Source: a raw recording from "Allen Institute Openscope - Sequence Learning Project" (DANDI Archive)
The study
Head-fixed mice on a running wheel passively watch three 2 s greyscale natural movie clips (A, B, C) while four visual cortical areas are imaged at two depths each. Random-order sessions come before and after training sessions with a fixed A-B-C order. The study asks whether cortical neurons come to predict a learned sequence, and whether this is common to several areas.

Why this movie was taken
It is one recording of many, an unselected excerpt 3 min into a training session (repeats 31-41 of 500; 2 earlier training sessions on record). Awake male mouse, 132 days old, Cux2-CreERT2;Camk2a-tTA;Ai93: GCaMP6f in upper-layer excitatory neurons, brighter when a cell fires. Two-photon, one plane, V1, 275 µm deep. Left: fluorescence, fixed contrast. Right: dF/F against each pixel's median in this clip, 0% black to +29% white; flickering speckle is noise. 142 frames, about 0.42 s apart, 59.32 s; each averages 4 raw frames, so faster changes are blurred. Smoothed; motion-corrected by the authors; bleaching not corrected. Pixel 1.16 µm. Clips run back to back: A starts at 0.8 s, B 2.8, C 4.8, then every 6 s or so. Wheel speed is about 0, except 2 cm/s at 12-18 s, 15 at 54-57 s and 41 from 57 s.

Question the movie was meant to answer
Which cells, if any, change in brightness, when, and is this related to particular clips, their order or running?

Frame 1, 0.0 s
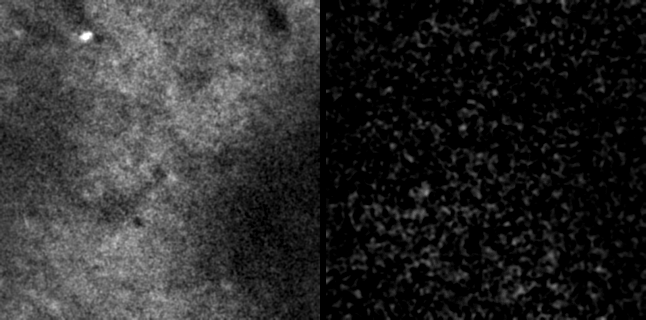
The neurons here are upper-layer excitatory cells of primary visual cortex, imaged 275 µm down, probably deep in layer 2/3 or near layer 4. Visual input reaches V1 through the thalamus, and local and feedback connections shape the response. When a neuron spikes, calcium enters and GCaMP6f brightens within tens to hundreds of milliseconds, then fades over up to about a second, so each 0.42 s frame pools many possible spikes. The experiment asks whether a fixed A-B-C order leads these cells to anticipate the next clip, beyond simply responding to its content.

At this moment the mouse is still and the last part of clip C should be on screen. Population activity looks low: the dF/F is mostly speckle, slightly denser in one half of the field, which could be weak neuropil activity or noise. One faint patch there may be a weakly active cell, but a single frame cannot settle that. Resting fluorescence is mainly a haze, probably from unresolved dendrites and axons, with few distinct somata. Narrow dark gaps are probably blood vessels, and the broad dim region may lie beneath a surface vessel. One compact body is very bright yet near its own median, so it is not transiently active now; it may be a strongly expressing or unhealthy cell, or autofluorescent material.

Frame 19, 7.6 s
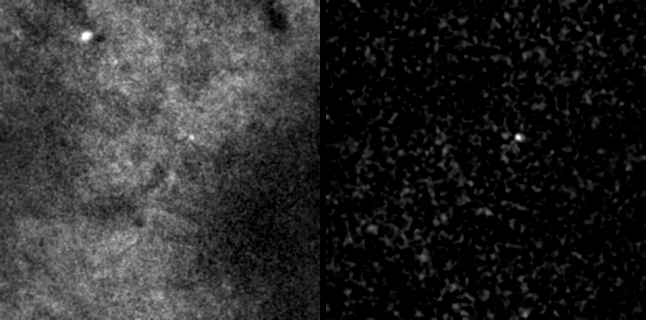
Single cells or processes fire briefly and at different moments, the sparse pattern typical of upper-layer excitatory neurons. Soon after clip A begins, an elongated patch brightens right beside the weak patch noted earlier, making real activity there more likely, and a site near the upper edge flashes at 1.7 s; both are gone by 2.5 s. The strongest burst of this interval comes at 5.5 s, about 0.7 s into clip C, when an upper central cell jumps far above its median and a weaker patch just below the constantly bright body joins it. The cell has largely faded by 6.3 s. Now, about 0.8 s into the next A, a compact spot about 6 µm across is bright in both fluorescence and dF/F; that is small for a soma, so it may be a dendrite or the cap of a cell. The rapid fading fits GCaMP6f after short bursts.

The mouse is still, so running cannot explain these. No repeat of A has yet been seen to drive the same site, so clip preference or prediction is untested. The speckle rises and falls field-wide, strongly around 3.4-5.5 s, and at least as much in the dim region with little GCaMP; that suits stray screen light better than neuropil input.

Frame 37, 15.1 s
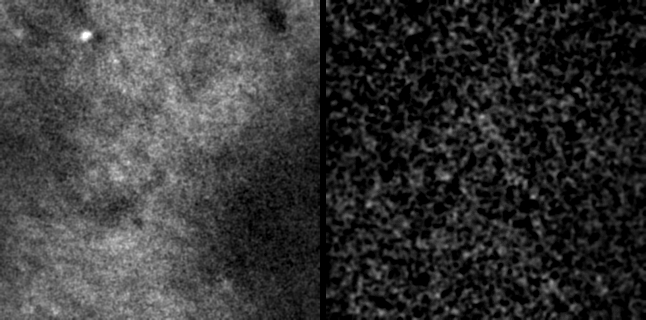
Activity stays sparse, and the local signals are brief. The compact structure active at 7.6 s is dark by 8.8 s, consistent with a short burst and GCaMP6f decay. It is not lit at 13.9 s, about 1.1 s into the next A. This first, imperfect repeat test therefore gives no support for reliable drive by A, though a response slightly earlier could be missed. A different small cell or process is active at 11.4 s, about 0.6 s into C. At 11.8 s a cluster of about three neighbouring sites beside the dim region follows, and it has mostly faded by 12.6 s; one appearance cannot establish a preference for C. A single spot flashes at 14.7 s, late in A.

At 15.1 s, just after B begins, the haze of unresolved processes is diffusely raised, with one faint central patch near a site also weakly raised at 11.4 s. Shared neuropil input, perhaps from visual drive or arousal, could do this, but the dim region rises too, so stray screen light probably contributes. Slow walking is a poor sole explanation: the haze was already raised at 11.4 s, before movement, yet low at 12.6 s, after it began. Nothing here demonstrates sequence prediction.

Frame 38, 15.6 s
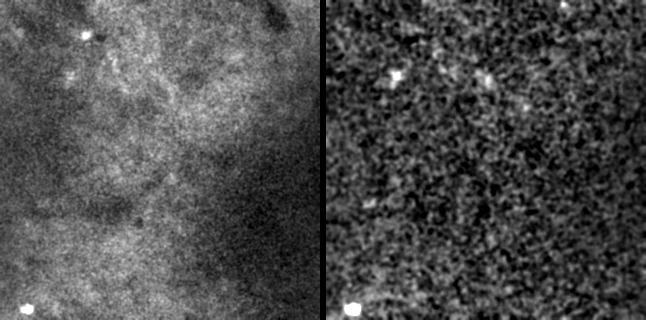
Several neurons or processes become active together about 0.8 s into clip B, the most synchronous local activity described so far. The strongest is a compact, roughly soma-sized structure near the field's edge: it goes from indistinct to far above its median within one frame (0.42 s). That abrupt rise fits a burst of spikes loading the cell with calcium, although GCaMP6f cannot give the spike count. A weaker, irregular patch below the constantly bright body also appears in both fluorescence and dF/F, perhaps a soma with adjoining dendrite, and a few fainter sites join it.

The speckle is also denser across the field, so shared neuropil input may accompany these events. Slight focus movement could contribute to that, but is a poor explanation for such a strong local rise while the bright body barely changes. Visual drive by B is plausible. Slow walking began about 3 s earlier, so its onset is not an immediate trigger, though arousal could raise gain. Only repeats can show whether B recruits these cells.

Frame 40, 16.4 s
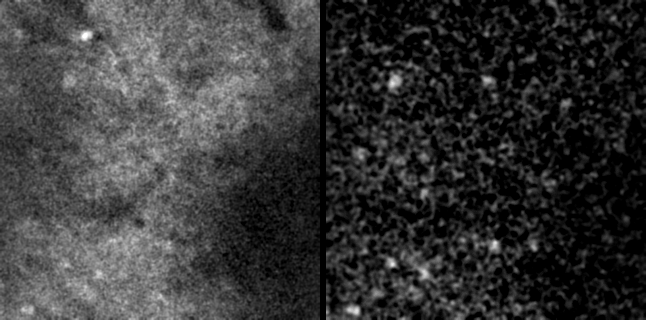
The neurons recruited during clip B fire in a staggered way rather than as one volley. The edge cell has peaked and fades over about 0.8 s, as expected when a burst ends and calcium is cleared. A small spot beside it lights up at 16.0 s, perhaps a process or neighbour, and is gone by 16.4 s. A compact site in the upper field, already weak at 15.6 s, peaks at 16.0 s and then drops. Such offsets could mean that cells prefer different moments of B, but one pass cannot show it.

By 16.4 s, about 1.6 s into B, the haze falls abruptly across the field, while weak spots appear elsewhere. About 70% of that fall is shared by the dim region, where little GCaMP signal exists, so less stray screen light is its likely main cause; the remainder, confined to the brighter tissue, may be falling neuropil activity. The field stays put to within half a micrometre sideways, so lateral movement is not the explanation, although a small focus shift cannot be excluded. Slow walking continues throughout.

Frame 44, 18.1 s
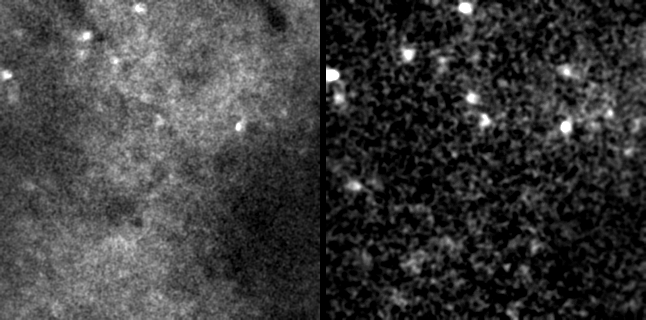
Neurons now fire in succession through clip C, ending in the broadest recruitment described so far. A compact cell or process bordering the dim region jumps far above its median at 16.8 s, stays high at 17.2 s and fades by 17.7 s; a site at the side edge and one near the upper edge rise with it, along with several weaker ones. A neighbour of the first is bright by 17.7 s and remains so at 18.1 s. Both are lit at 17.7 s, so these are two structures, not one displaced by movement. Another central site follows a brief course, from 17.2 to 17.7 s.

At 18.1 s, about 1.3 s into C, at least ten separate sites are active, several also distinct in fluorescence, while the bright body and vessel gap barely change. They include the patch just below the bright body that also lit in C at 5.5 s. A shared visual feature of C could drive them together; arousal is an alternative, although walking is slow and about to end. The 16.8 s rise falls at the B-C boundary, so late B, C onset and anticipation cannot be separated at this frame rate. Later repeats of C must decide.

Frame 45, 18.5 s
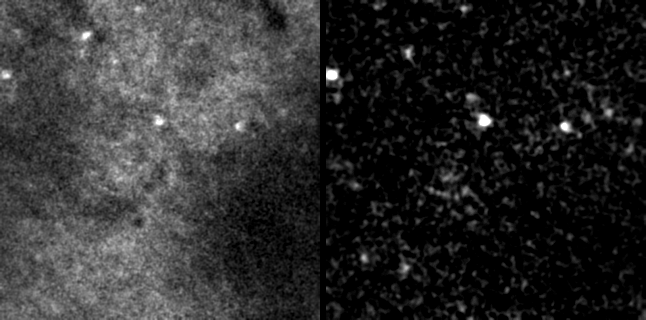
The broad recruitment during C collapses as most neurons stop firing and clear calcium, while a few stay active and one intensifies. By 18.5 s, about 1.7 s into C, the site at the upper field edge has nearly faded, and the patch just below the constantly bright body has dimmed with several weaker sites. That patch lies about 30 µm from the one lit in B at 15.6 s, so the two are different structures. A central cell or process, already weakly lit at 18.1 s, becomes one of the brightest structures, so its firing probably peaks later. The structure bordering the dim region and one at the side edge remain well above their medians, which suggests longer or renewed bursts.

The haze also falls, including in the dim region, much as it did late in B. Reduced shared input is possible, but more than half of the fall is shared by that dim region, so less stray screen light probably accounts for much of it. Walking has just ended, so clip content and falling arousal cannot yet be separated. The next A has not quite begun.

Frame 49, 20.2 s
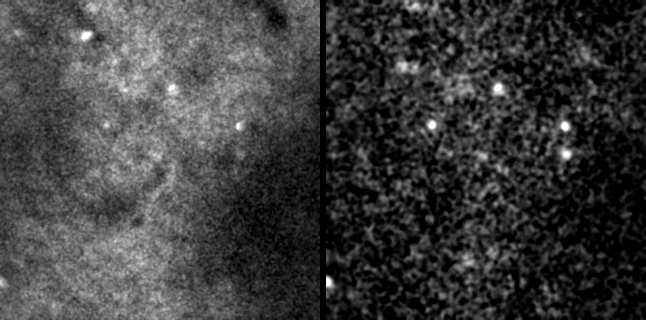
The neurons hand over from the end of clip C to a different active set in clip A, with the mouse now still. The central cell or process stays bright about 0.5 s past A onset, then almost vanishes within one frame (19.4 to 19.8 s). Its firing may have outlasted C, but calcium lingering from late C could account for part of this. The side-edge structure fades more gradually, while two sites flare at 18.9 s, at the C-A boundary: one near the dim region and a smaller one beside the constantly bright body.

By 20.2 s, about 1.4 s into A, about six sites are active. Two, including one bordering the dim region that was also lit late in C, had begun to rise at 19.8 s. That cell dims and brightens again, suggesting a second burst rather than a strict preference for C. The upper central cell that burst in C at 5.5 s is also lit.

The haze rises again without walking, so locomotion is not required for it. The rise is far larger in the brighter tissue than in the dim region, so here shared neuropil activity is more likely than stray light. Prediction remains untested.

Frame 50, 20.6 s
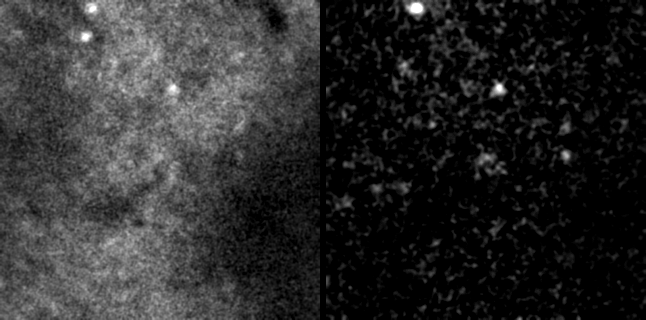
The active set changes again about 1.8 s into A, as most neurons lit at 20.2 s stop firing while another bursts. A site at the upper field edge goes from faintly raised to one of the brightest transients in one frame. It lies about 55 µm along the edge from the site that faded late in C, so it is a different structure, and nothing yet shows it firing in C. The upper central cell stays high, suggesting continued firing; it also burst in C at 5.5 s, so it is not specific to A. Three others lose nearly all their signal and a fourth fades only partly. Such fast loss fits short bursts with quick calcium clearance, perhaps in small processes.

The haze drops field-wide, even in the dim region, as it did late in B and C. Three falls near clip ends, now without walking, hint at a link to clip timing, through shared input and stray screen light together. B has not quite begun, so the new burst could be late-A drive; anticipation remains untested.

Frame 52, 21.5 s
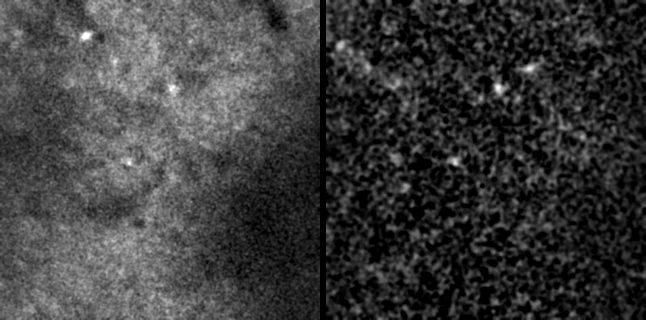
The neurons fall nearly silent at the A-B transition, then a different, sparse set becomes active early in B. The upper-edge cell loses almost all its signal in one frame (20.6 to 21.0 s), as after a short burst, though so fast a fall may be helped by a focus shift. The upper central cell dims and then brightens again by 21.5 s, about 0.6 s into B, probably through renewed firing, since its fluorescence dips and recovers too. Two compact sites join it, one also distinct in fluorescence, perhaps small processes.

The haze sinks further at 21.0 s, then surges across the whole field, including the dim region. Strong speckle also came during B at 3.8 and 15.6 s, which strengthens a link to the clip, but so uniform a rise points to stray screen light or focus as much as neuropil. No site matches the strength of the edge cell at 15.6 s, about 0.2 s later in B, so the next frame is the fairer repeat test. The mouse is still.

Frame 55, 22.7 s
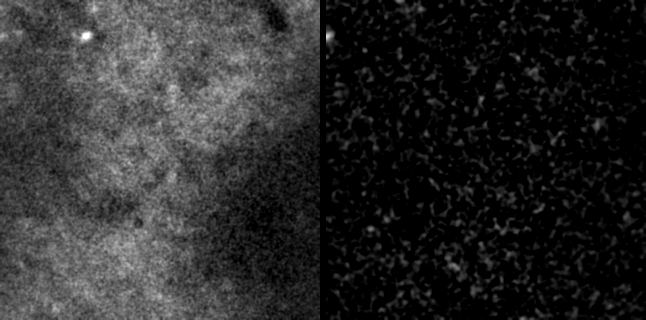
The neurons pass activity between small sites through mid-B, then most fall silent before C. At 21.9 s, about 1.1 s into B, the site brightest at 21.5 s dims while a close neighbour bursts. Both remain distinguishable in fluorescence, which favours two structures with different timing over one displaced by movement. A third site strengthens further off, then both active sites fade at 22.3 s and are nearly gone by 22.7 s, as expected after short bursts.

The soma-sized edge cell that fired so strongly at 15.6 s stays silent through this B, so B does not drive it reliably. A side-edge structure lights at 22.3 s and persists, but it lies at a different edge and is another cell or process.

The haze also falls late in B, as in the previous B, but now without walking. This strengthens a link to clip timing. About three-quarters of the fall is shared by the dim region, so it is probably mostly stray screen light. C has not quite begun.

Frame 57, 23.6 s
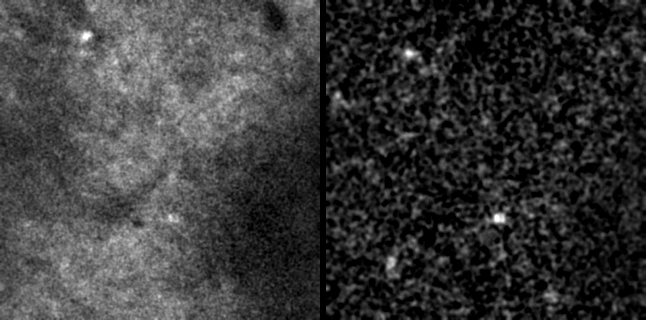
The neurons fall briefly quiet as B gives way to C, then a few fire about 0.8 s into C. The side-edge structure active late in B loses its signal by 23.1 s, about 0.3 s into C, when only a weak upper-edge site stands out. By 23.6 s a compact structure beside the dim region jumps far above its median and is also distinct in fluorescence, probably a burst in a small soma or process. The patch just below the constantly bright body, a lower patch and two fainter sites join it.

Two of these have fired in C before. The compact structure was part of the cluster active at 11.8 s, about 1.0 s into C, though it stayed silent in the C between. The patch below the bright body lit in C at 5.5 and 18.1 s and has not been seen in A or B; the patch that fired in B at 15.6 s is a different structure about 30 µm away. This hints at repeated drive without establishing it, and firing after C onset needs no prediction.

The haze rises across the field, including the dim region, without walking, so stray screen light probably contributes.

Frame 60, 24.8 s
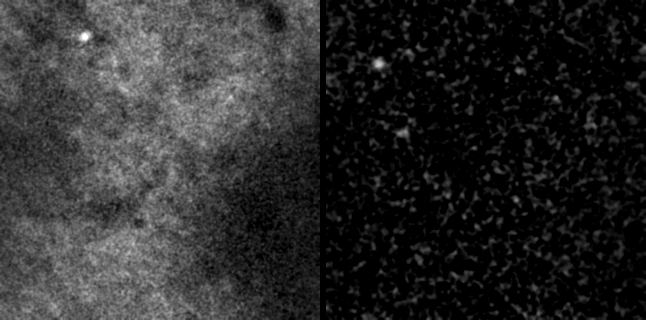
The neurons pass firing through the second half of clip C and then fall mostly quiet as A approaches. At 24.0 s, about 1.2 s into C, the patch just below the constantly bright body intensifies and an upper-edge site joins it, while the structure beside the dim region is already fading. Both active sites also lit at 18.1 s, at nearly the same point in C, and dimmed one frame later in each pass. Neither has yet been seen in A or B, so this is the best repeat so far, probably driven by C's content.

At 24.4 s another compact cell or process bursts, distinct in fluorescence too, and has almost vanished by 24.8 s. A small site beside the bright body then lights near the C-A boundary. The same site flared at 18.9 s, at the previous C-A boundary, but late C, A onset and anticipation cannot be separated there.

The haze falls late in C again without walking. The dim region accounts for about half of that fall, so stray screen light and neuropil probably both contribute.

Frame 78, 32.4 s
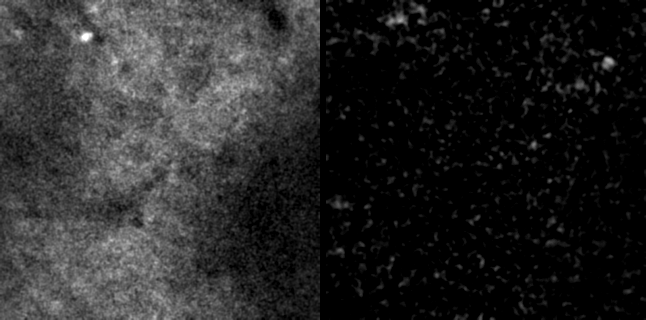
The neurons keep firing in brief, changing groups, and this interval spans a full pass through A, B and C into the next A with the mouse still. About 1.3 s into A (26.1 s) six or seven compact cells or processes are active together. Two of them also fired at the same point in the previous A (20.2 s), a sign of repeated drive. At 26.5 s the upper-edge site that burst late in the previous A lights again; all are quiet by 27.3 s, early in B. At 28.6 s, late in B, activity nearly vanishes, a third successive late-B fall in the haze, three-quarters of it shared by the dim region and so probably mostly stray screen light.

About 1.5 s into C (30.3 s) a compact cell below the bright body bursts strongly, having begun at 29.9 s, and the side-edge cell of 18.1 s fires at the same point in C. The bursting cell is not the patch that lit in earlier C clips, which shows little here.

The haze rises soon after A onset (31.1 s) and falls by 32.4 s. Then the upper-edge site is weakly active for a third successive late A, with another near the side edge. That makes late-A drive plausible, although anticipation of B is not excluded.

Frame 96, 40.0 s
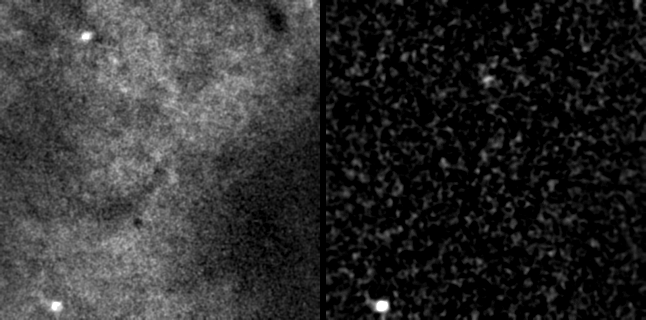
The neurons mostly stay quiet between isolated bursts through a full A-B-C cycle, with the mouse still. A compact cell or process fires from 33.2 s, about 0.4 s into B, and fades through 34.1 s. A site near the side edge, weakly lit from 32.4 to 33.2 s, is quiet early in the next A (37.4 s), then rises at 38.3 s and bursts strongly at 38.7 s, about 1.8 s into A. Two passes of unequal strength cannot separate late-A drive from anticipation of B here. In a random-order session of this mouse five days later, however, the same place lit late in six of nine A clips, whichever stimulus came next, so A's own content is the better explanation.

At 39.5-40.4 s, in B, a compact lower-edge cell is intensely active. It lies about 30 µm from the edge cell of 15.6 s, so it is another neuron. A weaker upper-field site at 40.0 s is one that also fired in B at 15.6-16.4 s. The haze is high in both B clips, but the dim region rises with it, so stray screen light is probably a large part.

The patch just below the bright body is not evident at 36.2 s, about 1.3 s into C, so any drive by C is unreliable.

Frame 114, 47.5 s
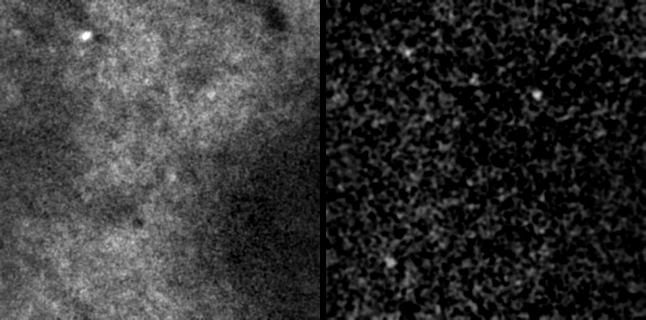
The neurons go back to isolated bursts separated by near-silence over one C-A-B cycle and into the next C, with the mouse still. The lower-edge structure that fired at 40.0 s in B is dark by 41.2 s and still dark at 46.3 s, about 1.4 s into the next B, so B does not seem to drive it reliably. At 42.1 s, about 1.2 s into C, a soma-sized cell in the upper field gives the strongest burst of the cycle and then fades quickly.

About 0.9-1.3 s into A (43.8-44.2 s) a compact cell or process bordering the dim region fires. At 44.6 s, about 1.7 s into A, the upper-edge site that lit late in several earlier A clips bursts again, joined weakly by the side-edge site of 38.7 s. Such repeated timing suggests drive by late A, but in a fixed order it cannot by itself exclude anticipation of B. Both are quiet just after B onset.

Late in B (46.7 s) two neighbouring cells fire, and one becomes brighter at 47.1 s as C begins. By 47.5 s it is fading and three sites are active, one of them the patch just below the bright body, which partly restores the case for repeated but unreliable drive by C.

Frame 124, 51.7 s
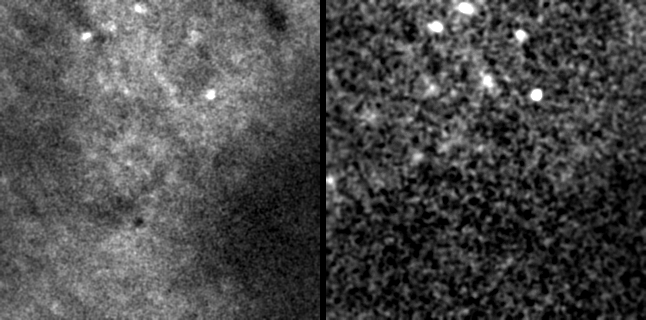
The neurons go from near-silence at the A-B transition to one of their strongest joint bursts, about 0.8 s into B. At 48.0 s, about 1.1 s into C, the patch just below the bright body peaks, at its usual point in C. The side-edge cell, also active in C at 18.1 and 30.3 s, rises with it and stays lit until 50.1 s, about 1.2 s into A. That is repeated firing across the boundary, since GCaMP6f decay after one short burst should have dimmed it. At 50.5 s the late-A upper-edge site lights weakly, and the field is then almost silent at 50.9 s, giving no sign of broad firing in anticipation of B.

By 51.7 s at least five compact structures are far above their medians, several also distinct in fluorescence. The strongest had fired in the previous B (45.9 s) and again across the B-C boundary at 47.1 s. A central site fired at a similar point in B at 15.6 and 40.0 s, but the other strong sites differ from earlier B clips, so content alone is a poor explanation for the whole group. The wheel is still, but running starts about 2 s later, so rising arousal may add gain. The haze rises mainly in the brighter upper field, more than twice as much as in the dim region, unlike uniform stray light.

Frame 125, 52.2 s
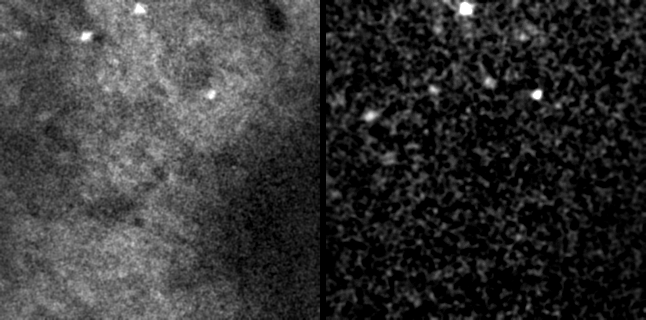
The neurons' joint burst breaks up about 1.3 s into B, as most stop firing and two hold on. The upper-edge cell stays far above its median and looks slightly stronger in fluorescence. The compact structure bordering the dim region is still bright but smaller, so continued firing or residual GCaMP6f signal could explain it. The site beside the constantly bright body and one in the upper field lose most of their signal within one frame, while a central site fades only partly. Meanwhile a weak patch toward the side edge strengthens, so at least one cell probably peaks later, as in earlier staggered bursts.

The haze falls with them, mainly in the upper field where it had risen, which suits a drop in shared neuropil input better than uniform stray light. A fine process and a small dark gap blur, however, so a focus shift may exaggerate the fastest losses. Running has not begun, so a steady build-up of arousal toward it is a poor fit, although a brief arousal change remains possible.

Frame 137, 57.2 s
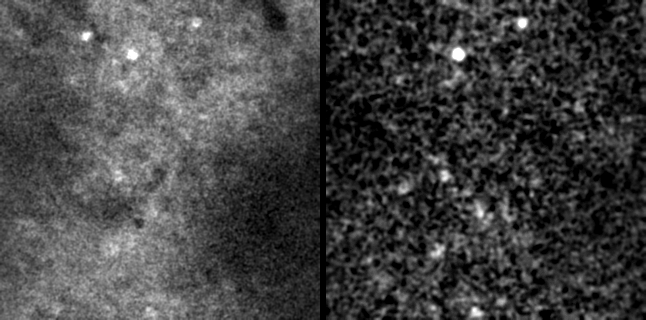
The neurons fall nearly silent at C onset (53.0 s), burst in small groups through C, quiet again early in A, and then several become active together at the A-B transition as running speeds up. At 53.9 s, about 1 s into C, the patch just below the constantly bright body lights close to its timing in earlier C clips, while the mouse is barely moving. That is its fifth clear response in nine C clips, and it has not been seen in A or B. An elongated neighbour nearer the side edge outlasts it, and a second cell beside this one bursts by 54.7 s. At 55.1 s, as A begins, a small central site fires once.

Moderate running alone does not recruit the population, since 55.5 s is almost quiet. Recruitment builds from 56.4 s and is clear at 56.8 s, when a cell near the upper edge bursts strongly with several weaker sites, around the end of A. At 57.2 s, about 0.3 s into B, it is fading while a second cell bursts and the haze surges. Locomotion is known to raise visual responses of V1 pyramidal cells (PMC5030095), so arousal probably adds to visual drive. The rise straddles the boundary and the running change, so it cannot be read as anticipation. The dim region supplies part of the haze, but tissue brightness had already risen above it at 56.0 s.

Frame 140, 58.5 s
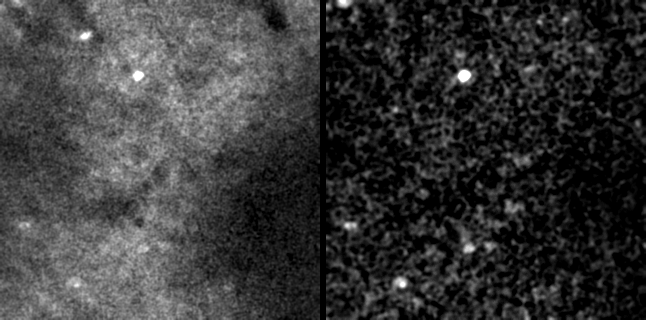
The neurons pass firing through clip B in a staggered sequence while the mouse runs fast. The stronger of the two cells lit at 57.2 s stays high at 57.6 s, whereas the other has faded by then. At 58.1 s, about 1.2 s into B, the first is dimming as a close neighbour bursts far above its median. Both are lit together in fluorescence and dF/F, so they are two structures. The neighbour holds through 58.5 s, probably by continued firing, as three weaker sites appear in the lower field. A similar handover came about 1.1 s into B at 21.9 s, but between a different pair of sites some 45 µm or more away, so it is not a repeat of the same sequence.

Four to eight sites are now active in each frame, against one or two in most of the still period, so fast running coincides with broader though still staggered firing. The haze falls late in B again, but the dim region falls by almost the same amount, which points to stray screen light. The extra brightness of the tissue itself stays raised, as expected if neuropil activity remains high during running, although a focus shift is possible. C has not quite begun, so the late sites could be late-B drive; anticipation stays untested.

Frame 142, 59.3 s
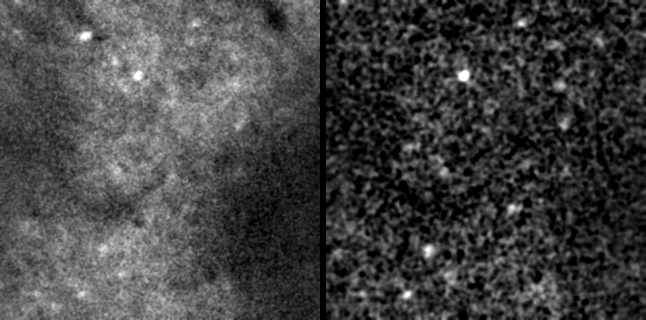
The neurons fall quieter again as B gives way to C, apart from one cell or process that keeps firing across the boundary. The neighbour that burst at 58.1 s stays far above its median at 58.9 s, about C onset, and is still bright but smaller at 59.3 s. Lasting over a second, this fits repeated spiking better than GCaMP6f decay after one short burst. The lower-field sites lit late in B almost vanish by 58.9 s, so nothing suggests they anticipate C.

About 0.4 s into C, a different set of mostly weak sites appears, including two compact ones in the lower field; their firing can follow C onset without prediction. The haze collapses and rebounds despite steady fast running. The dim region rebounds almost as much as the tissue, so this swing is probably mostly stray screen light.

Over the minute, bursts are brief and usually sparse, and most sites do not repeat with the clips. A few do: a patch in C, two sites late in A. Active sites are more numerous during the last three seconds of fast running, but one bout cannot establish the cause. Prediction stays undemonstrated.

